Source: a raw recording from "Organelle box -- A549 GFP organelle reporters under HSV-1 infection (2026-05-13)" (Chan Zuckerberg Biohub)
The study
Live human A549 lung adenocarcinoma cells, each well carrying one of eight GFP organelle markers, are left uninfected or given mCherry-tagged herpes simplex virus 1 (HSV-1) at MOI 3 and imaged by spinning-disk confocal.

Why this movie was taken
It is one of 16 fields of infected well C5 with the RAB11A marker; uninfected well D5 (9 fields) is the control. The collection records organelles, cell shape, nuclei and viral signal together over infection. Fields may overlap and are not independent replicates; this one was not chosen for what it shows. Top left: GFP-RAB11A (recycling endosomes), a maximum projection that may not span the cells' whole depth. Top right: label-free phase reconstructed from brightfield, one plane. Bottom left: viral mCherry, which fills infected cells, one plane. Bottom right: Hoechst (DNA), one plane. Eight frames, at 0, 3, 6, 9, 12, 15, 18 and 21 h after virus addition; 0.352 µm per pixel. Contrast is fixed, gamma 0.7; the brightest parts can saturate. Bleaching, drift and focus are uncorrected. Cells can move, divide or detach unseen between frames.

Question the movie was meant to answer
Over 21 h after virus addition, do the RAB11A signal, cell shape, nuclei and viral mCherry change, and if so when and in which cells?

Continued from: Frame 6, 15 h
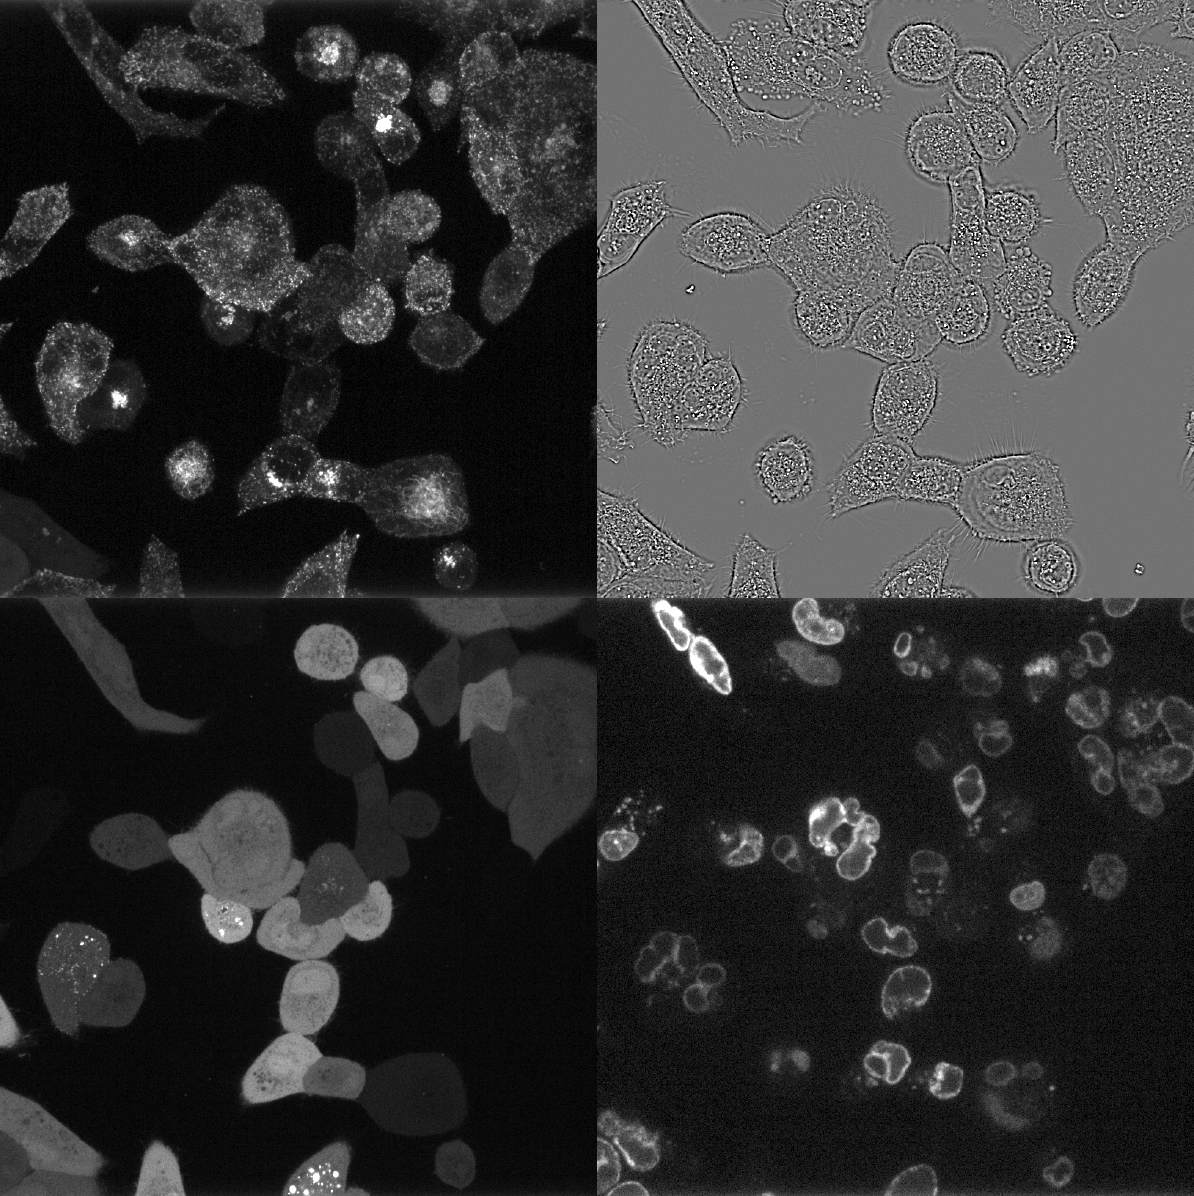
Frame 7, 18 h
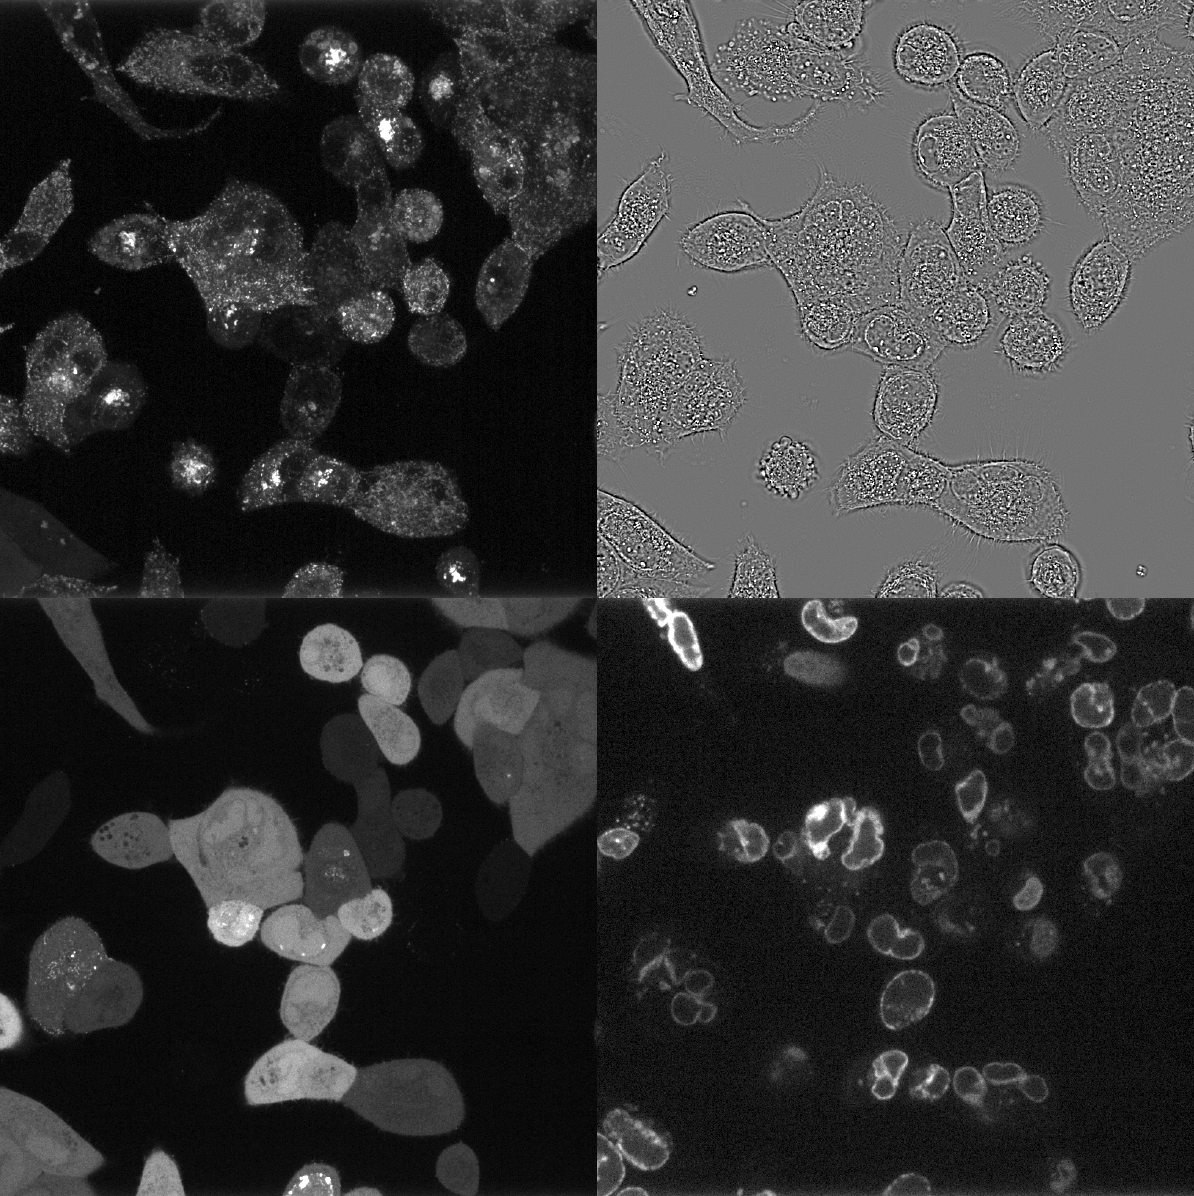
Infection is still deepening, but recycling endosomes do not all move inward. In the probably fused lower-right cell, GFP-RAB11A has dispersed from its dense, thread-rich mass into an even mesh as mCherry rose and rimmed nuclear lobes came into view. One partner's endosomes may have spread through the shared cytoplasm, or altered microtubules or motor attachment may have released them. Conversely, the large central body has gained clumps near its nuclei. A small blebbing cell at the lower left has a bright RAB11A cluster with mCherry only barely above background, so clustering can precede clear viral expression.

The mCherry-excluding spaces have enlarged: in the upper rounded cell their summed cross-section rose from about 6 to 16 µm² in 3 h, close to the RAB11A cluster. They are more numerous in the cell left of the central body. They are probably swollen vesicles or vacuoles, possibly endosomal.

The sharp mCherry step between the two joined lower cells has vanished, leaving their nuclei within one nearly even bright area and closer together. Fusion driven by viral glycoproteins would explain this, though catch-up expression could too. The step between the central body and its elongated neighbour has also faded. The right-hand spindle cell is now faintly positive, while the spread upper-left cell stays nearly negative with an evenly filled nucleus.

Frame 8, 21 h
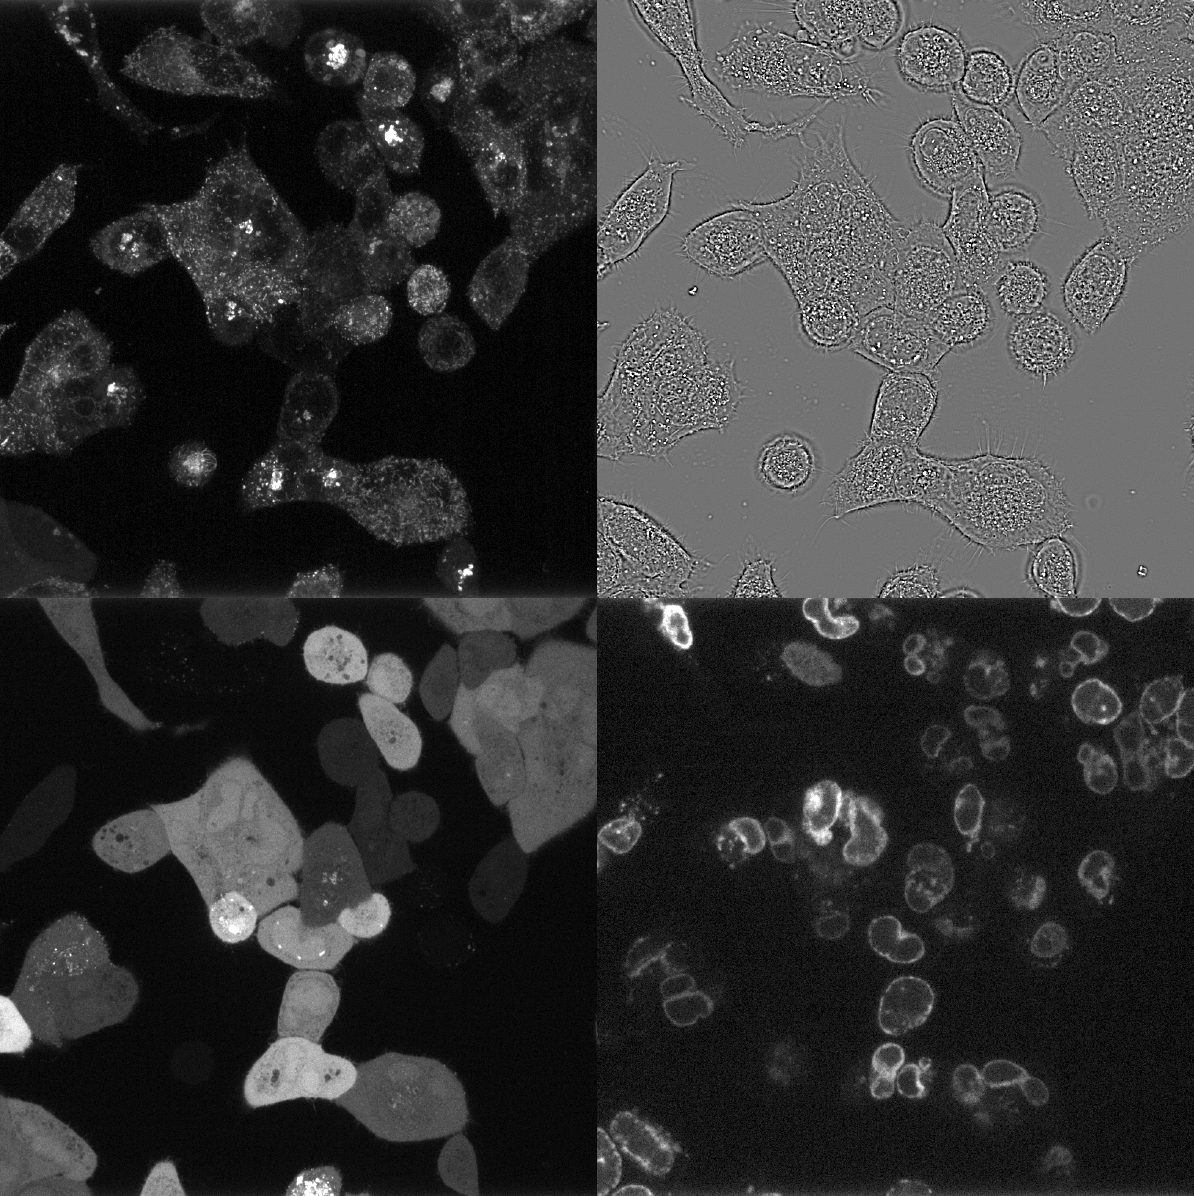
Infected cells are now mainly enlarging vacuoles while mCherry still climbs in late expressers. In the upper rounded cell and the joined lower pair, mCherry-excluding spaces take up more area, and in the cell left of the central body fewer, larger ones remain; they often lie beside or within RAB11A clusters. Swollen endosomes are one guess, but the GFP projection cannot show whether RAB11A lies on their membrane. RAB11A clusters persist in the rounded cells and in the joined pair, although mean RAB11A brightness over the cells has roughly halved since 0 h, against a fall of about a quarter in the uninfected well, so bleaching alone may not explain it.

The joined pair's nuclei now touch, strengthening the case for fusion. Its sharp step against the large lower-right cell remains even as that cell brightens and gains mCherry spots, arguing against free cytoplasmic mixing there. The central body has re-spread upward despite strong mCherry and rimmed nuclei, so late expression need not mean rounding.

The small lower-left cell has stopped blebbing and is now faintly but clearly mCherry-positive, consistent with late-starting infection. The spread upper-left cell stays nearly negative, with scattered puncta and an evenly filled nucleus: infection and its effects remain asynchronous at 21 h.

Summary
HSV-1 replicates its DNA in the nucleus, then assembles and envelopes capsids using host membranes; RAB11A marks the recycling endosomes that may serve this late traffic. At 0 and 3 h, A549 cells formed flat islands with scattered RAB11A puncta and some juxtanuclear hubs; one rounded cell was barely mCherry-positive at 3 h. By 6 h many cells had rounded or blebbed, although only one was clearly positive. At 9 h more than a dozen were positive, and chromatin in several had moved to the nuclear rim, consistent with expanding replication compartments. By 12 h most of the field expressed mCherry, RAB11A had condensed beside the nucleus in a subset, and separate cells in the centre and right island had probably fused into multinucleate bodies; further mergers followed at 15–18 h. Clustering spread at 15 h, then diverged: one probably fused cell dispersed its RAB11A by 18 h while other clusters persisted. Vacuoles were visible by 12–15 h and enlarged to 21 h. One spread upper-left cell stayed nearly negative, with dispersed puncta and an evenly filled nucleus.

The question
Largely answered: all four features change, but asynchronously. mCherry is barely detectable in one cell at 3 h, clear from 6 h, widespread by 12 h and still rising in some cells at 21 h. Cell shape changes mostly by 6 h, often before detectable mCherry, and partly reverses by 12 h, alongside probable fusion. Hollow, rimmed nuclei rise from under a tenth of those measured at 6 h to about three in ten at 9 h and six in ten from 12 h. RAB11A clusters strongly in a subset at 12 h and more at 15 h, but some bright mCherry cells keep dispersed puncta; its mean brightness over cells falls by about half over 21 h. In the uninfected well, cells spread, divided and stayed mCherry-negative, hollow nuclei remained rare, dense RAB11A clusters did not develop, and RAB11A brightness fell only by about a quarter. Rounding, chromatin rimming and clustering therefore go with infection, although one well per condition cannot separate virus from other effects of the inoculum; focus, bleaching and the single-plane channels limit intensity comparisons.

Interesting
1. Cells probably fuse, selectively. By 12 h a positive central cell and a negative neighbour share one even mCherry body holding both sets of nuclei, and the right island becomes a sheet with at least five nuclei. The joined lower pair loses its mCherry step by 18 h and its nuclei touch by 21 h, while its step with the larger neighbour persists. Syncytia are more typical of mutant HSV-1 than untreated wild type (PMC5962101), and the strain is not given. Fairly high confidence; overlap with catch-up expression is the alternative. Test with a membrane label, photoactivated cytoplasmic tracer and gB-null virus.

2. mCherry-excluding vacuoles appear by 12–15 h and enlarge to 21 h, often beside or within RAB11A clusters. They may be swollen endosomes, or another compartment crowded into the same region. The spaces are clear; their identity is uncertain. Test with RAB5, RAB7 and LAMP1 markers, a fluid-phase dye and electron microscopy.

3. Many cells round or bleb by 6 h before detectable mCherry, and several later re-spread. Uninfected cells imaged the same way did not, so early viral action on adhesion and cortex, or another effect of the inoculum, is likelier than imaging stress. The reversal is fairly certain, its mechanism is not. Test with UV-inactivated virus, an immediate-early reporter, ROCK inhibition and caspase imaging at shorter intervals.

